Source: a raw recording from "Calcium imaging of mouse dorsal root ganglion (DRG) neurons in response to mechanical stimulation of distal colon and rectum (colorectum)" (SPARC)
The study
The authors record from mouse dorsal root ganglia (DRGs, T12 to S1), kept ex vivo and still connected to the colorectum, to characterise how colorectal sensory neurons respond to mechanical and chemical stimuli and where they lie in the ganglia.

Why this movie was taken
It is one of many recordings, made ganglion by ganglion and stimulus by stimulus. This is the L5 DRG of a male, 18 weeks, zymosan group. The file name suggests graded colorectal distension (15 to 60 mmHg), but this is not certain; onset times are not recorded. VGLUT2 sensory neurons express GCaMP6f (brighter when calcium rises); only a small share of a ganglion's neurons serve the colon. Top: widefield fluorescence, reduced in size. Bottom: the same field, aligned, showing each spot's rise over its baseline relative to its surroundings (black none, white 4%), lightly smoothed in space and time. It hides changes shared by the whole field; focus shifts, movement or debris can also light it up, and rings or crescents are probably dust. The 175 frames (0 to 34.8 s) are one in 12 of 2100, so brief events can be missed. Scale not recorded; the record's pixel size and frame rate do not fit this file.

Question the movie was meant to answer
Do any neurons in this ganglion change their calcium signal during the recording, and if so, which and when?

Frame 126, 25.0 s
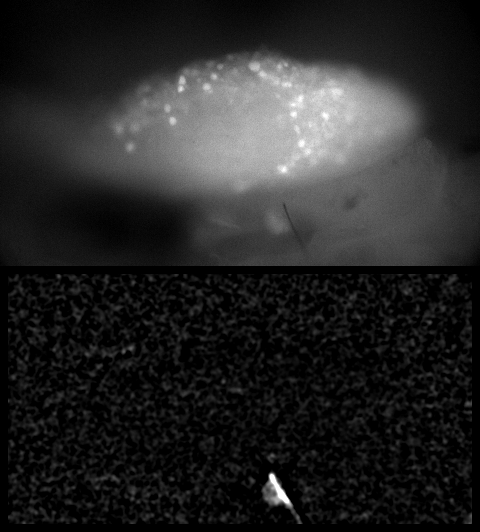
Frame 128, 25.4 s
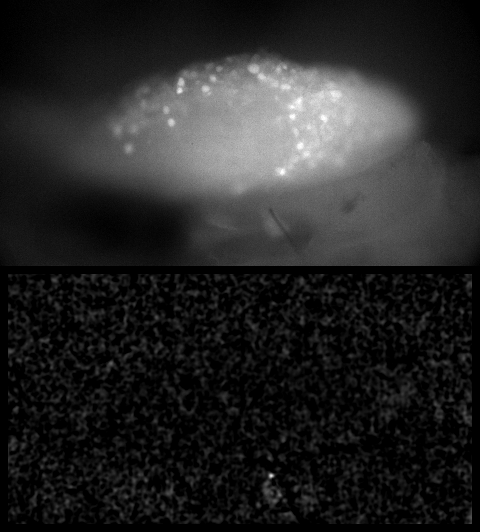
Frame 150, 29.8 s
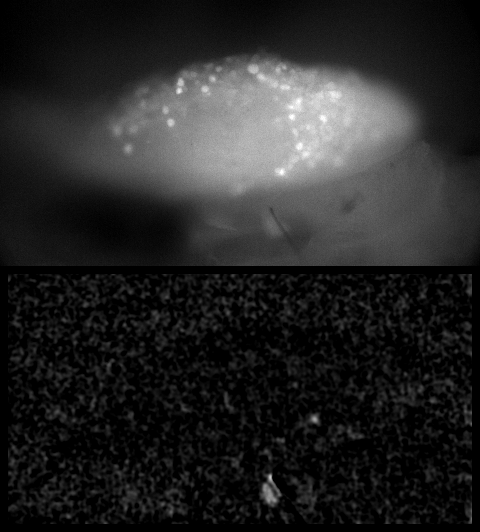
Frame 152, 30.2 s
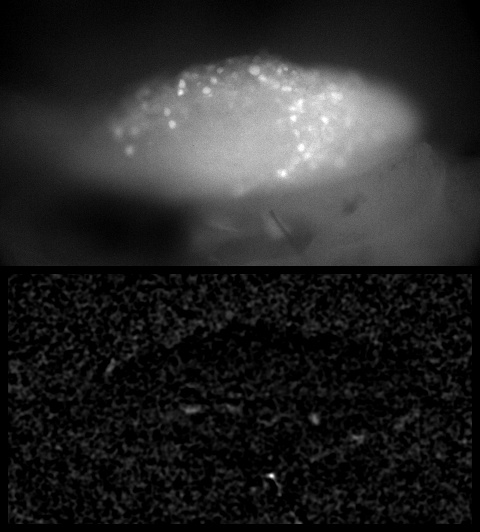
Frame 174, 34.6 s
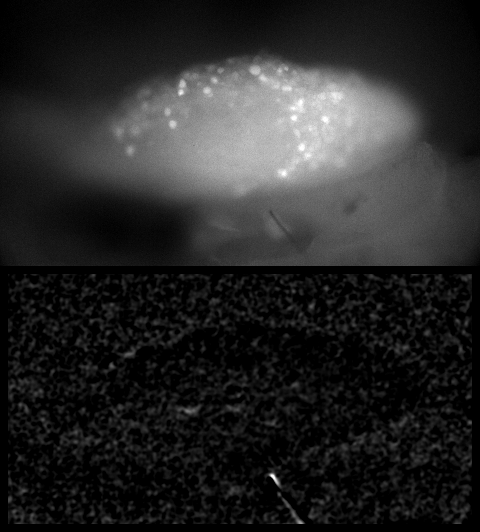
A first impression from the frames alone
One sensory neuron shows a single calcium transient during the fourth probable distension. Seen: a compact spot is absent at 27.8 s, clear at 28.8 and 29.8 s, dimmer at 30.2 s and faint by about 31 s. The notes put the onset at 28.2 s, the peak near 29.1 s at almost 4% over surroundings, and the decay time constant near 1.4 s. The spot keeps its place on the tissue and falls smoothly through the 30.0 s jump, which optical dust or displacement would not do. Established: a run of spikes invading a soma raises GCaMP6f this way. Inference: this is a high-threshold colorectal afferent, a spontaneously active cell or a neuron serving another organ.

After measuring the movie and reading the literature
One late calcium flash in a gut-stretch recording
In one recording of one mouse sensory ganglion, a single nerve-cell-sized spot brightened once, about three seconds into what was probably the fourth and strongest stretch of the bowel, and one event cannot show whether the stretch caused it.

What cannot be tested comes first. There are no recorded valve times, no repeat of the top pressure and no full-rate frames here, and the one internal repeat test went against an evoked response: the cell shows nothing comparable in 0 of 3 earlier stimulus epochs. The claim is therefore one event in one cell.

That event is real. After independent registration of the raw panel, the strongest brightening between 27 and 30 s is a round, soma-sized spot beside a bright soma, not on it. It is flat to 28.0 s, climbs to about 4% over its surroundings in one second and decays with a time constant near 1.1 s. None of 300 control positions exceeds 0.54%. The rise is present in raw, unregistered frames within its epoch, so neither the difference panel nor alignment made it; it spans more than a dozen kept frames, so taking one in 12 did not make it either, though that could hide faster detail or other brief events. Two things weaken it: the baseline had sunk beforehand, so over earlier epochs the peak is about 3%, and the raw fall is steepest at the 30 s jump in light and position, so the smooth decay seen by the reader owes something to the map's smoothing. A run of spikes is the natural cause, but is inferred.

Stimulus times can be partly recovered. The field dims in four five-second epochs, the last 25.0-30.2 s, matching the published 15-60 mmHg steps, and in one long epoch in the shear movie. The fourth-distension label is reasonable but inferred. Onset is 3.1 s into it.

A high-threshold colorectal afferent fits Guo 2019, where all seven L5 colorectal afferents were of that class, and the lack of a shear response. Against it stand the late onset, the silence when 30 and 45 mmHg were probably applied, a rise slower than the authors' criterion, and no repeat. A random event would fall in this epoch 15% of the time. Cells elsewhere in the dataset flash singly or irregularly, or are bright from the first frame, and spontaneous DRG transients are published. I put evoked at about 47% and spontaneous or other-organ firing at about 48%.

It is the only convincing event in this movie, but injected 2% events were missed 40 of 40 times, so other weak responders are possible.

Distension-evoked transients are the subject of the source paper; this cell is not in the text I read. Only the late, single-step timing would be new, and that rests on one event.

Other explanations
1. Spontaneous firing or a neuron of another organ: about 48%. For: one event; a random onset falls in epoch four 15% of the time (5.2 of 34.8 s) and in some dim epoch about 57%; two spots in T13 20200312 are bright from the first frame, and S1 cells flash once (one at 17.8-24.4 s) or at irregular times, although stimulus times there are unknown. The L5 20200617 spot (190,347) has six listed events between 15.4 and 34.8 s, irregularly spaced, one starting at 28.0 s; without markers this helps neither side. Against: no transient in the preceding 28 s nor in the 35 s shear movie.
2. Movement, focus or alignment artefact: about 3%. Against: tissue still during the rise; the rise is present without registration within epoch four; 300 control positions flat. For: comparison with earlier epochs depends on registration.
3. Drifting debris or dust: about 2%. Against: cell-sized, keeps its place on the tissue.
A contraction late in the step is a variant of the evoked reading: no ganglion movement accompanies it, but colon pressure is unrecorded.

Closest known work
Nearest: PMC6513768 (Guo 2019, opened by word search). Same: GCaMP6f mice, same stepped distension; 7 of 791 colorectal afferents in L5, all high-threshold muscular. Differs: that class responds at 30, 45 and 60 mmHg; here one event, late in the probable fourth step. Left as new: only the late, single-step timing, in one cell, untested.
PMC7991386 (opened): same laboratory and preparation, 456 neurons; no late single-step case in the text read.
PMC11017743 (opened by word search): spontaneous DRG transients in vivo, 7.9% of cells in saline controls, 17-24% after mBSA; supports rival 1; differs in GCaMP6s, in vivo, somatic.
PMC3791392 (not opened; abstract opening only): stretch-activated firing of mouse colonic afferent endings.

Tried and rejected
Motion, focus, haze, saturation and dust as causes. Same cell in shear: no event. First automatic event list: dominated by border and motion artefacts, not used. Uniform map count: usable only above about 1.8% because weaker entries include non-cell structures, and T13 20200924 gave 40 noisy entries. Spot (190,347) in L5 20200617: first dismissed as noisy and edge-like; the count shows it is compact and recurrent, but it cannot be timed to steps. Step times from brightness in the other distension movies: none visible.

